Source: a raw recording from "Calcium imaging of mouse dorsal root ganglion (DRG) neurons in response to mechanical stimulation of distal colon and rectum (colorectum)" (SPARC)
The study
The authors image dorsal root ganglia (DRGs) kept connected to mouse colorectum ex vivo, to characterise how colorectal sensory neurons respond to mechanical and chemical stimuli and where these neurons lie across thoracolumbar and lumbosacral DRGs.

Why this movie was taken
It is one of many recordings, made ganglion by ganglion with distension or mucosal shear of the colorectum; it was not chosen for what it shows and may be uneventful. It shows the L1 DRG of mouse 20200323 (male, 18.1 weeks, zymosan group). The file name suggests graded distension (probably 15 to 60 mmHg); onset times are not recorded. VGLUT2 sensory neurons express GCaMP6f (brighter when calcium rises); only a small share of a ganglion's neurons serve the colon. Widefield. Top: fluorescence as deposited, reduced in size. Bottom: same field, aligned, each spot's rise over baseline relative to its surroundings (black none, white 5%), lightly smoothed; whole-field changes are hidden, and focus shifts, movement, debris or dust can light it up. 166 frames, one in 12 of 1984, so brief events can be missed. No time stamps (complete recordings in this series last about 30 to 35 s); scale not recorded.

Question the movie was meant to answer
Do any neurons in this ganglion change their calcium signal during the recording, and if so which, when and how?

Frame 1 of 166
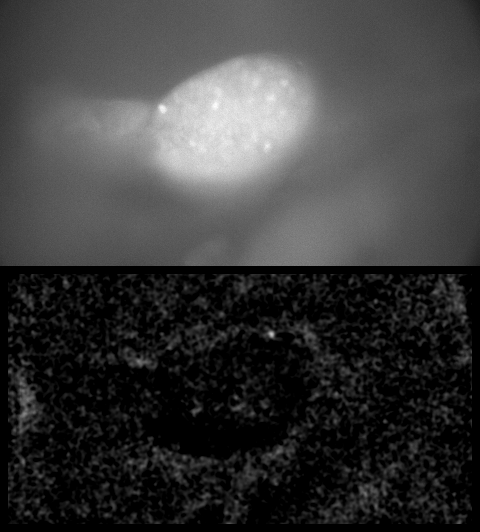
The L1 dorsal root ganglion holds the cell bodies of sensory neurons, each sending one axon branch to the periphery and another to the spinal cord. Here the ganglion is a compact oval, with a paler bundle, probably its nerve or root, leaving one end. In colorectal afferents, stretch of the gut wall opens mechanically gated channels at the endings. Spikes then travel to the ganglion, where the soma's voltage-gated calcium channels open and GCaMP6f brightens within a fraction of a second, fading more slowly as calcium is cleared. Graded distension, if that is the stimulus, would test which neurons are recruited and at what pressure. Intracolonic zymosan is known to sensitise such afferents, but one ganglion cannot show that.

At this moment the ganglion looks largely quiet. VGLUT2 neurons give a diffuse glow, much of it probably out-of-focus cells and tissue autofluorescence, and a handful of somata stand out. Their brightness may reflect strong expression, shallow position, high resting calcium or poor health, and none of the brightest is clearly above its own baseline. One small spot on the ganglion's margin is raised by a few percent: possibly a neuron already active, but slight movement or defocus at this steep edge could produce it too.

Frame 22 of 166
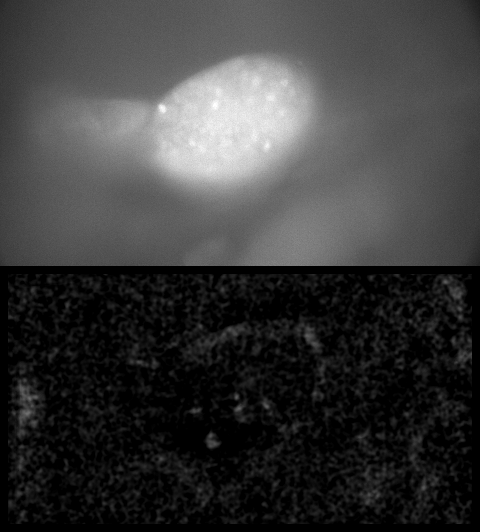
The ganglion shows weak, scattered calcium changes, with no strong recruitment of neurons, and it has barely moved so far. Two compact spots in its lower half rise by about 2% over their surroundings, out of step. The central one peaks within about the first second and is nearly back by frame 20; its neighbour, beside the bright soma near the lower far margin, peaks at about frame 13 and declines more slowly. Neither decline comes with a displacement or a loss of sharpness, so calcium being cleared after sparse firing is likelier than drift. With no stimulus marker, nothing links them to distension.

A third spot, near the lower margin, is less secure. It appears around frames 7 to 8, just as the whole ganglion brightens by about 3% in one step, the upper rim shows a broad arc and the raised spot on the margin vanishes. A small refocus could produce all of these, although the faint plateau that the third spot then holds could still be sustained firing.

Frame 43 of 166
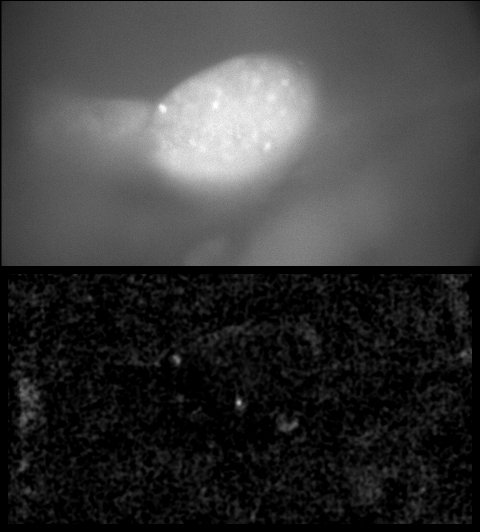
The ganglion begins to shift toward its nerve, first at about frames 22 to 23 and again at frame 40, by about 1% of its length in all. This ganglion's two other distension recordings show such early pulls, while two mucosal-flow recordings show none, so gut stretch tugging the attached nerve is the likely cause.

L1 neurons still show no broad recruitment. The central cell reaches a low near frame 29, then rises again to a compact peak of about 2%. Renewed firing would do this; it starts almost two seconds after the first shift, if the recording has the usual length, in a cell that was already active beforehand, so I would not call it distension-evoked. The spot near the lower margin holds its plateau to about frame 34, then fades over roughly two seconds, as calcium clearance would produce. Toward the far end from the nerve, a third signal builds gradually and stays up; its crescent shape fits a soma changing focus at least as well as sustained firing. The newest spot, on the upper flank near the nerve, appears with the second shift, so movement at that steep edge is likelier than calcium.

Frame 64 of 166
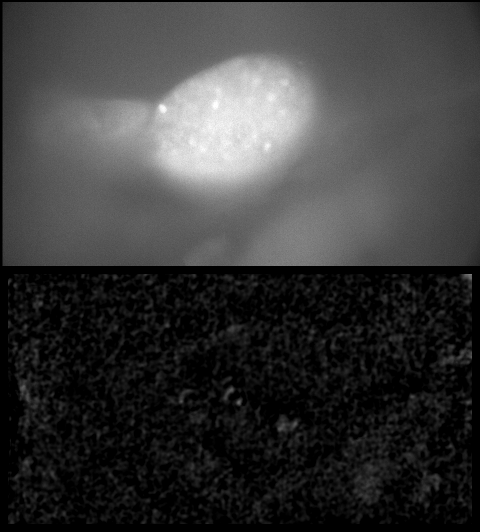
Calcium in the central neuron, my best candidate, falls back over about frames 45 to 57, roughly two and a half seconds if the recording has the usual length, which fits clearance after a short burst. The ganglion slips back almost to its starting position at frames 46 to 47. The pull then lasted about 4.9 seconds, close to the 5-second pressure steps used in a similar preparation [PMC6513768], so the first distension step has probably just ended. The upper-flank spot fades with this return, as an edge effect should.

From about frame 54 the ganglion is pulled again, and two thin arcs appear toward the nerve side, one beside the central cell. Both light the same side, and both lie where other recordings of this ganglion carry fixed marks in the camera's view, so tissue sliding across specks in the optics explains them better than two neurons firing. A faint point also returns at the central cell's own site. The crescent at the far end persists through the return, so displacement alone does not explain it and slow calcium remains possible. No wider recruitment is visible.

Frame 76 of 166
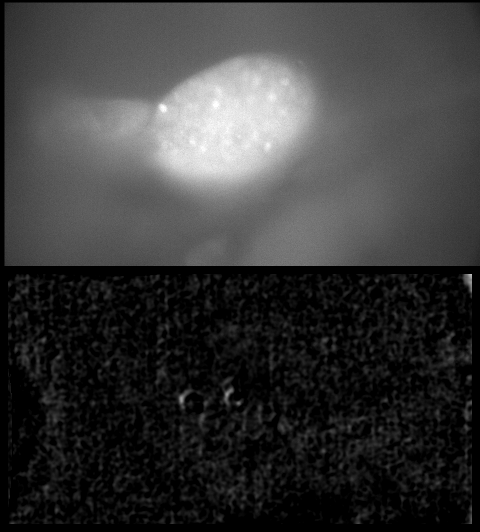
The central neuron brightens for a third time, while the ganglion is pulled further toward its nerve, to about 3% of its length. The compact point at the cell's own site strengthens to about 2% over its surroundings by frame 73, then starts to fall. The two arcs beside it behave differently: they stay lit on the nerve-facing side around a dark centre, as tissue sliding across fixed specks would. Those specks predict a much smaller change at the point itself, so renewed firing is the better reading there. The three rises are spaced roughly 6 to 8 seconds apart, if the recording has the usual length, and the first came before any pull. Intermittent firing of the cell's own would fit, though the second and third fell within pulls.

The signal toward the far end from the nerve loses its crescent form, briefly becomes a more compact point, then nearly disappears. Calcium clearance after sustained firing could look like this, but the ganglion's movement could also remove it. No new neurons are recruited, although the second pull exceeds the first, as a higher distension step would.

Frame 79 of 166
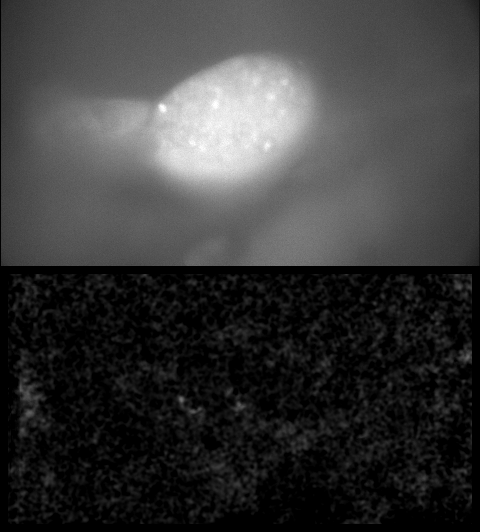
The second pull lets go: over about half a second, if the recording has the usual length, the ganglion returns almost to its starting position, some 4.9 seconds after it moved off. The arcs keep their form at first, then break up together with this return. Calcium clearance should fade the cytoplasm as a whole, not move the signal around a dark centre, so both arcs are best read as fixed specks sliding across aligned tissue.

The spots that remain are more interesting. The one nearer the nerve shrinks to a compact point that stays lit although the ganglion is back near rest, so a small calcium rise in a neuron there is possible. Beside the central cell only a weak spot is left; that cell had begun to dim before the release, so calcium clearance probably contributed. A faint new segment along the lower edge of the nearer arc still looks like an edge of its speck. The faint brightening beyond the ganglion, around the nerve, is too diffuse to be a neuron and fits a displaced edge of the illumination.

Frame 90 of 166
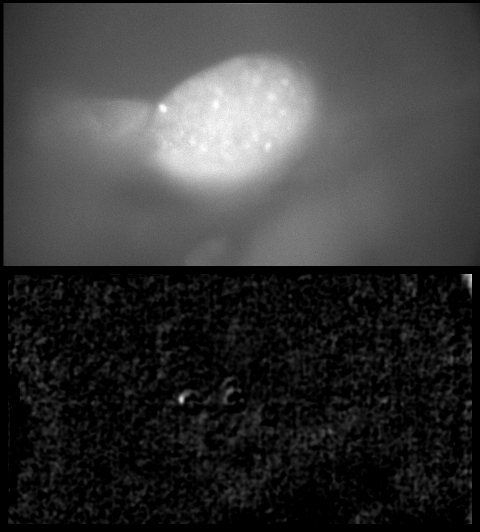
One neuron near the nerve side now looks credibly active. While the ganglion rests near its starting position, for about 1.4 seconds if the recording has the usual length, the compact point nearest the nerve stays about 3% brighter, relative to its surroundings, than at nearly the same position in the first frames. A fixed speck cannot change without displacement, so slowly raised calcium in a small soma is the likelier cause. It has been building since about frame 20, too gradually to count as a brief distension response.

Then a third pull begins. Within about half a second both remaining spots become arcs again, opening downward or away from the nerve, a widening blank margin shows that the tissue has shifted, and the haze around the nerve fades. This reversal with displacement is the work of specks in the optics. The central neuron is near a low; its earlier rises remain credible, because its first decline came while the ganglion was still. Pulls like these also appear in this ganglion's other distension recordings but not with mucosal flow, so distension probably drives the movement, without any broad recruitment of neurons.

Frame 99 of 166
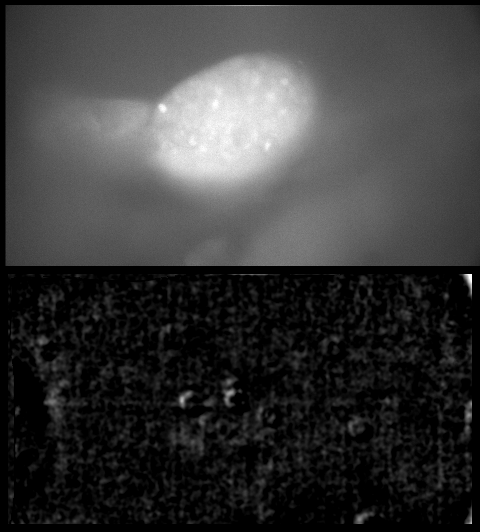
L1 neurons still show no convincing calcium response over this interval, roughly two seconds if the recording has the usual length. The preparation keeps drifting: the blank margin widens again, and the two arcs change with it. The one nearer the nerve thickens into a C opening away from the nerve, and the one beside the central cell becomes a brighter, more compact pair of spots. A faint ring now appears beyond the ganglion's far end, where no sensory somata are visible. That favours specks in the optics over firing neurons, as do faint straight lines crossing tissue and background alike.

A diffuse patch also builds slowly in the lower part of the ganglion near the nerve. Several deep, blurred neurons raising calcium together could produce it, but it is weak, has no soma outline and grows alongside a similar haze far out along the nerve, so defocus or uneven illumination is likelier. The bright somata show no matching rise, and nothing indicates a response to distension.

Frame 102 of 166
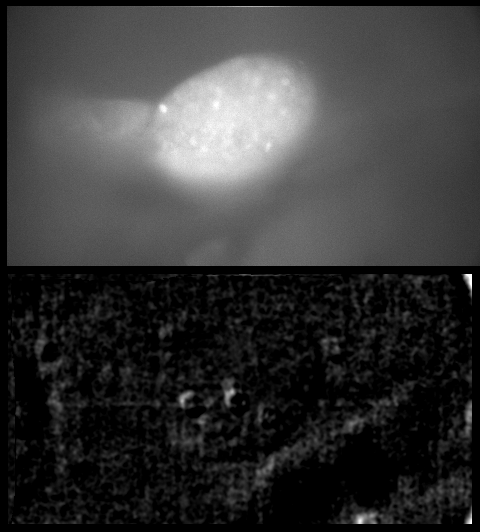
L1 neurons show no new calcium response; the main change is a dimming of the light over the tissue beside the ganglion. Over about half a second, if the recording has the usual length, an out-of-focus strip of tissue below and beyond the ganglion's far end loses up to about 15% of its brightness, and the ganglion's far edge begins to dim as well. A diagonal band seems to grow along the flank facing the ganglion, but fluorescence there falls too, by about 8%; it only looks raised because the strip beside it has lost more. Calcium spreading through axons is therefore not needed to explain it.

The ganglion hardly moves in these frames and its somata stay about as sharp, so a shift or defocus of the strip fits poorly. A shadow from something out of focus in the light path, perhaps fluid or overlying tissue, is likelier. The two arcs persist while the third pull is held, the one beside the central cell becoming more elongated, and the diffuse patch near the nerve does not grow.

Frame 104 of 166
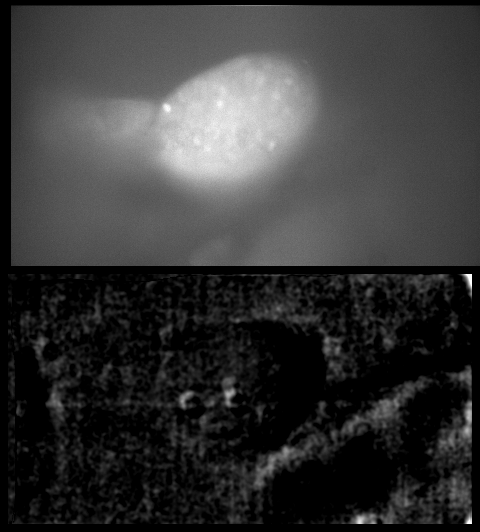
L1 neurons again show no calcium response; the dimming spreads from the neighbouring strip over the far third of the ganglion. Over about 0.4 seconds, if the recording has the usual length, the far edge has lost about 20% of its earlier brightness, the ganglion as a whole about 7%, and the empty background beyond it a similar share. GCaMP6f could dim as neurons clear calcium, but not in tissue and background alike, behind one broad, smooth border. The somata keep their contrast, so defocus does not explain it either; a shadow crossing the light path is likelier.

The faint raised fringe outside the upper and far margins, and the lengthening diagonal band, are not gains: fluorescence falls there as well, only less than beside them. The ganglion itself stays where the third pull has taken it, although its aligned image slips slightly toward the far end, which can sharpen the fringe. The two arcs persist, while the diffuse patch near the nerve weakens. A real response at the far end could now be masked.

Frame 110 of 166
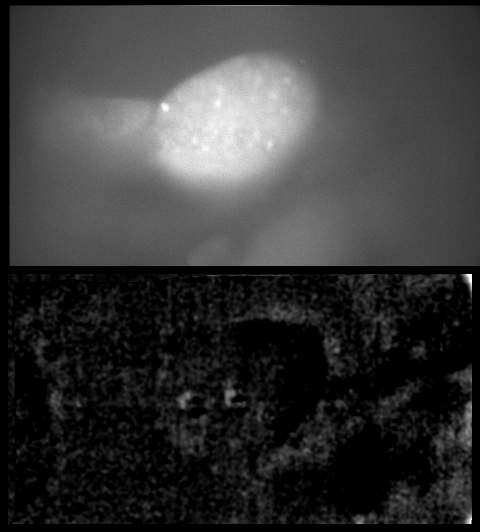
L1 neurons still show no calcium response; the third pull is still held while the dimming partly lifts. Over about 1.2 seconds, if the recording has the usual length, the ganglion creeps a little further toward its nerve, to about 6% of its length from where it began. The blank margin narrows slightly only because the image alignment recovers, not because the tissue settles back.

The diagonal band beside the ganglion fades and spreads as the neighbouring strip regains some light, which supports a shadow rather than calcium in axons. The ganglion recovers part of its lost brightness, but the far end is still more than 10% below its earlier level, and the loss reaches further along the upper rim, with its outer fringe still present. Falling calcium across so many neurons remains unlikely, because the background dims with them. The two arcs persist, slightly dimmer at the end, without spreading into a whole soma, as fixed specks under a held displacement should.

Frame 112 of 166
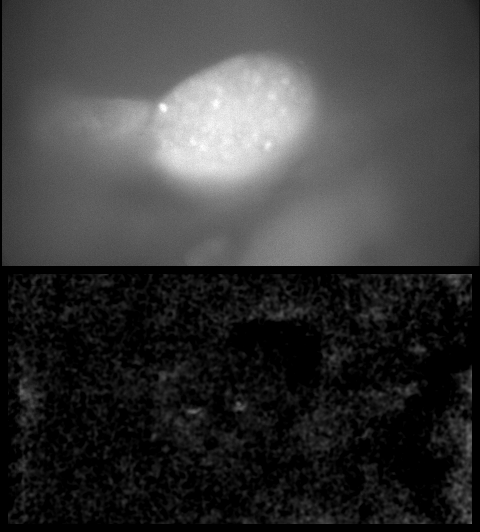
L1 neurons show no new calcium response; the third pull lets go. In a single step of about 0.2 seconds, if the recording has the usual length, the ganglion returns from about 6% of its length to about 1%. It had been held for about 4.8 seconds, close to the 5-second pressure steps used in a similar preparation [PMC6513768], so the end of a third distension step is the likely cause. The strip and most of the far end regain their brightness one frame later, while the upper rim stays slightly shaded and the diagonal band becomes a faint, diffuse patch.

The two arcs lose their nerve-facing sides first, leaving a short streak along one lower edge and a small spot beside the central cell. Their lit side has again changed with displacement, as fixed specks require. The compact point nearest the nerve, lit at the previous rest, is now absent, so calcium in that neuron has probably fallen during the pull. The central cell is slightly raised, too weakly to count as another response.

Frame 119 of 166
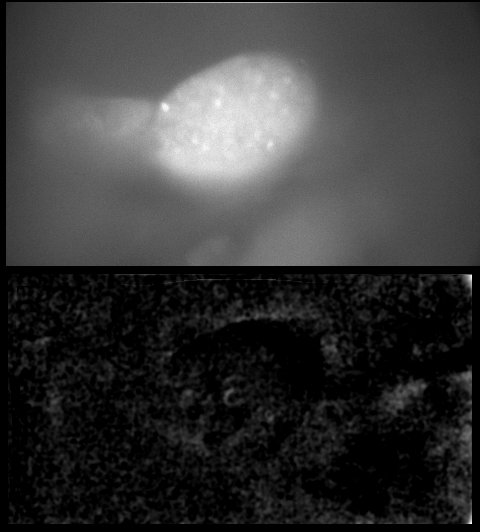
L1 neurons still show no convincing calcium response; the ganglion rests near its starting position, then a fourth pull begins. For roughly 1.2 seconds, if the recording has the usual length, little changes except that the streak and the spot beside the central cell gradually weaken. Then, in the last frame, the ganglion shifts toward its nerve and the blank margin reopens. In the same step the dimming returns over the far end and the neighbouring strip, and the below-baseline zone spreads along the upper rim toward the nerve. Neurons clearing calcium would not dim the background with them, so a shadow or changed lighting that comes with the movement remains likelier.

Beside the central cell, the signal becomes a C lit on its nerve-facing side, as it was during earlier displacements. This return again favours a fixed speck; its partner is now only a faint, rounded patch. The short rest between pulls resembles the earlier ones, as a programmed series of distension steps would.

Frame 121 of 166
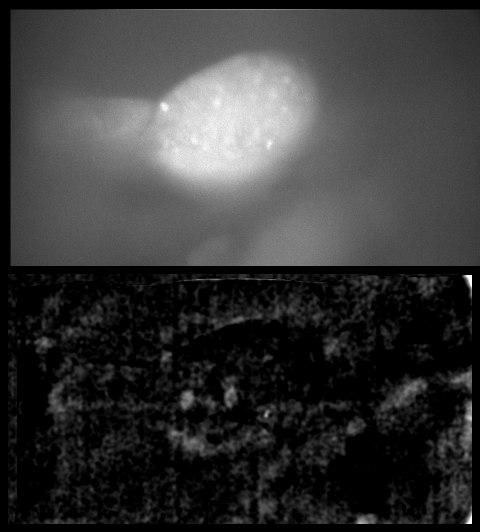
L1 neurons show no convincing calcium response as the fourth pull becomes the strongest so far. In one step of about 0.2 seconds, if the recording has the usual length, the ganglion moves to about 8% of its length from where it began, and the signals grow with it. The C beside the central cell and its rounded partner brighten together into filled ovals. A filled soma is what spiking would give, so shape alone no longer excludes neurons here. However, each oval has a dark patch just beside it, on the side toward which anything fixed in the optics would slide across the aligned tissue. Tissue leaving a speck's shadow would give this pair, and a larger shift would turn an arc into a full spot.

A small ring, then a short streak, appears at the bright soma near the lower far margin in the same frame as the jump. A square onset locked to movement suits refocusing better than calcium entry, though a small rise could be hidden. The diffuse lower patch and the band beside the neighbouring strip also strengthen, which again points to movement and uneven light.

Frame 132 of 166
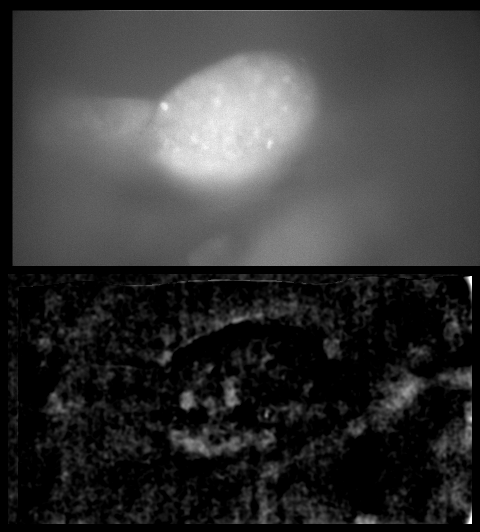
L1 neurons still show no convincing calcium response; the fourth pull is held and the ganglion creeps a little further toward its nerve. For roughly the first second, if the recording has the usual length, little changes. After that the below-baseline zone deepens and extends along the upper rim toward the nerve, its outer fringe strengthens, and the diffuse lower patch spreads into a band along the ganglion's lower side. The diagonal band outside brightens mainly in the last step, as the blank margin widens slightly. Deep neurons raising calcium together could light the lower side, but loss along one flank with gain along the other fits tilt, or movement through uneven illumination, better.

The two ovals persist without a clear decay, the one beside the central cell becoming more ragged. Sustained firing could hold a signal up, but so would a maintained displacement over fixed specks. The small signal at the bright soma near the lower far margin also holds, at about 1% over its surroundings, neither building nor decaying while the displacement lasts; that favours a focus effect over calcium.

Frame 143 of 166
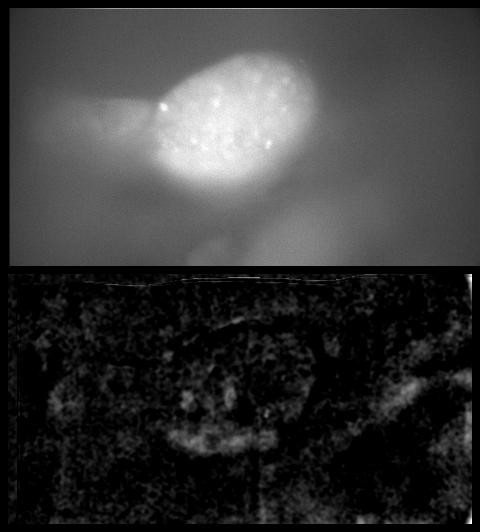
L1 neurons still show no convincing calcium response; the fourth pull deepens until almost the end of the interval, then begins to let go. The ganglion creeps to about 10% of its length from where it began and holds there; only in the last frame, about 0.2 seconds if the recording has the usual length, does it start back. That release comes some 4.9 seconds after the pull began, like those before it. The shading over the ganglion lifts slightly a few frames earlier, so the below-baseline zone retreats from the upper rim before the tissue moves.

The two ovals dim together in the final step, along with the dark patches beside them. Two neurons clearing calcium could fade in step, but that would not erase the neighbouring dark patches. The bright soma near the lower far margin keeps a streak that sharpens to a point mid-interval, then weakens. A small calcium rise is possible, but its tiny area and its link to the held displacement favour a focus effect. The lower-side band persists more than the other signals, so uneven illumination or tilt is likely; slow calcium in deep neurons is not excluded.

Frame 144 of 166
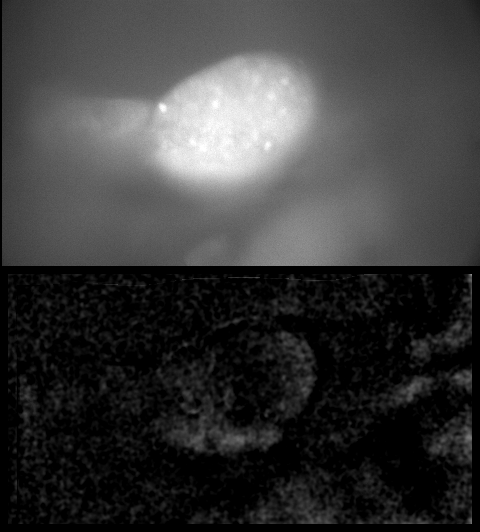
L1 neurons still show no convincing calcium response; the fourth pull is released, and the ganglion completes most of its return in a single step, about 0.2 seconds if the recording has the usual length. The blank margin nearly closes and the two ovals collapse to remnants. The one nearer the nerve leaves a short, hooked streak along its lower edge, much as after earlier returns. Two neurons clearing calcium would be unlikely to leave the same fragment at the same position each time, so fixed specks remain the better explanation. The streak at the bright soma near the lower far margin also fades with the return, as a focus effect should.

The far end now rises faintly above baseline as a broad crescent inside its margin, with a dark zone just outside. Many neurons gaining calcium together could brighten it, but no soma stands out, and the ganglion as a whole brightens by a few percent in the same step, as when shading lifts. The lower-side band outlasts the ovals, so it does not simply follow displacement; uneven illumination or residual tilt is probable, though slow calcium in deep neurons remains possible.

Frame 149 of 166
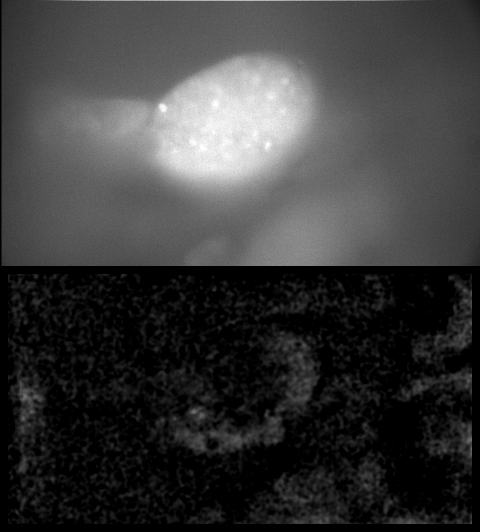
L1 neurons still show no convincing calcium response; the ganglion settles after the release, about 1% of its length short of where it started, without overshooting. The visible change comes mostly in the first 0.2 to 0.4 seconds of an interval of about one second, if the recording has the usual length. The far-end crescent strengthens, then holds or softens slightly. Many neurons gaining calcium together could do this, but similar diffuse patches strengthen near the edges of the field, well away from the ganglion, so changed illumination explains both better.

The hooked streak toward the nerve breaks up and ends as a small blob among bright somata. A tiny hook also appears at the edge of the bright soma near the lower far margin. Both could be focus effects, although a small calcium rise at the blob is possible. The central cell is below its usual level, so it adds no rise that the release might have triggered. The lower-side band loosens without fading away, so slow calcium in deep neurons remains unproven.

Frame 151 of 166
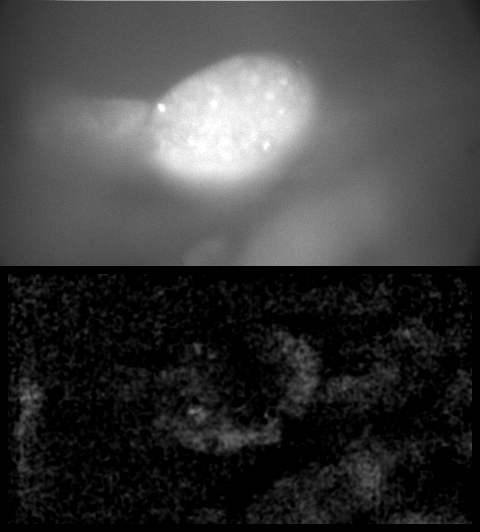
L1 neurons still show no convincing calcium response; the light over the field brightens while the ganglion stays where it is. Over about 0.4 seconds, if the recording has the usual length, the ganglion gains about 4% and tissue and background beyond its far end up to more than 10%, mostly in the second step. Neurons taking up calcium together could brighten the ganglion, but not empty background, so shading that came with the last pulls is probably lifting. The side blank margin disappears because the image alignment changes; the ganglion itself hardly shifts, and its somata stay about as sharp.

The patches near the edge of the field beyond the far end weaken while others appear closer to the ganglion, where no somata are visible; this fits a moving shadow too. The far-end crescent and lower-side band persist, so slow calcium in deep neurons is not excluded, though uneven illumination is likelier. The small blob toward the nerve also holds. A faint spot on the upper side nearer the nerve appears only at the end and is too weak to count.

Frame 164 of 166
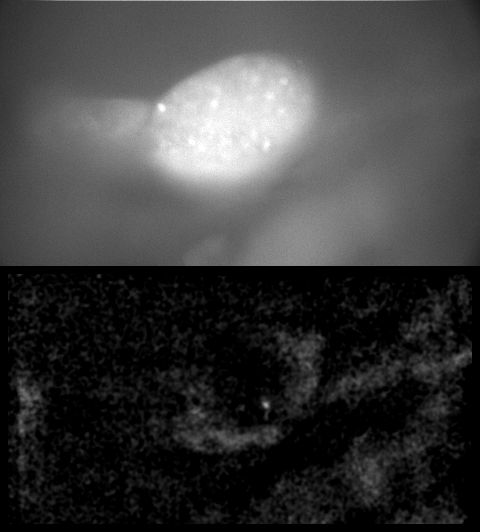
One L1 neuron now gives the clearest late sign of calcium entry. A compact signal, about as wide as a soma, emerges on the upper, inner side of the bright soma near the lower far margin, climbs by about 3% over its surroundings in roughly two seconds if the recording has the usual length, then holds. It lies where the bright soma's neighbour was raised at the start of the recording, so the same dim neuron has probably become active again. The ganglion is still throughout, sharpness does not improve and the bright soma itself does not rise, so refocusing explains it poorly. The slow rise and plateau would suit sustained firing. It starts well over a second after the last pull ended, so it is not a simple response to stretch.

The central cell reaches a low at about frames 152 to 157, then partly recovers. Beyond the far end, a diffuse patch lengthens into a band reaching the edge of the field, along a faint strand; slow movement or changing light on fibres or connective tissue fits better than calcium in axons. The crescent and lower-side band persist, the small blob toward the nerve fades, and the faint upper spot disappears.

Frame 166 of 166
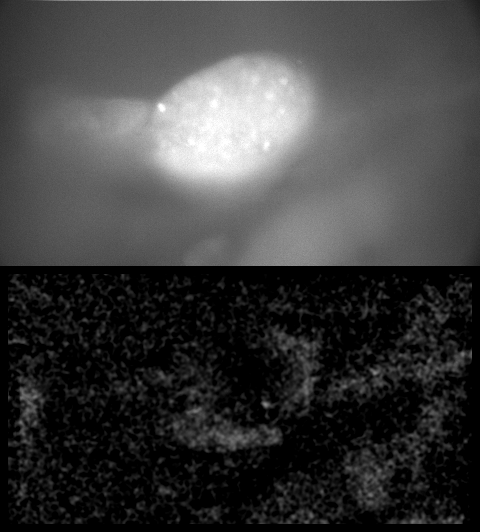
L1 neurons end the recording with one small calcium signal still up. Beside the bright soma near the lower far margin, the compact signal stays close to its plateau through the last frame, although it looks weaker on the coarser final background. With the ganglion still, sustained calcium in that dim neuron remains the likeliest reading. The whole ganglion dims by about 2% in these frames, so any slight loss need not be calcium clearance. The central cell is recovering from its low. The strand beyond the far end fades, while the far-end crescent and lower-side band persist, probably from uneven light or incomplete return of tilt.

Overall, three small somata are probable responders in the sense that their calcium changed: the central cell, with repeated rises; its neighbour beside the bright soma, raised early and again now; and the point nearest the nerve, raised slowly in mid-recording. None follows the four pulls, which probably mark distension steps, with growing or consistent responses, so none can be called distension-evoked. Movement, specks and shading could have hidden small responses, so the rest of the ganglion is not shown to be silent.

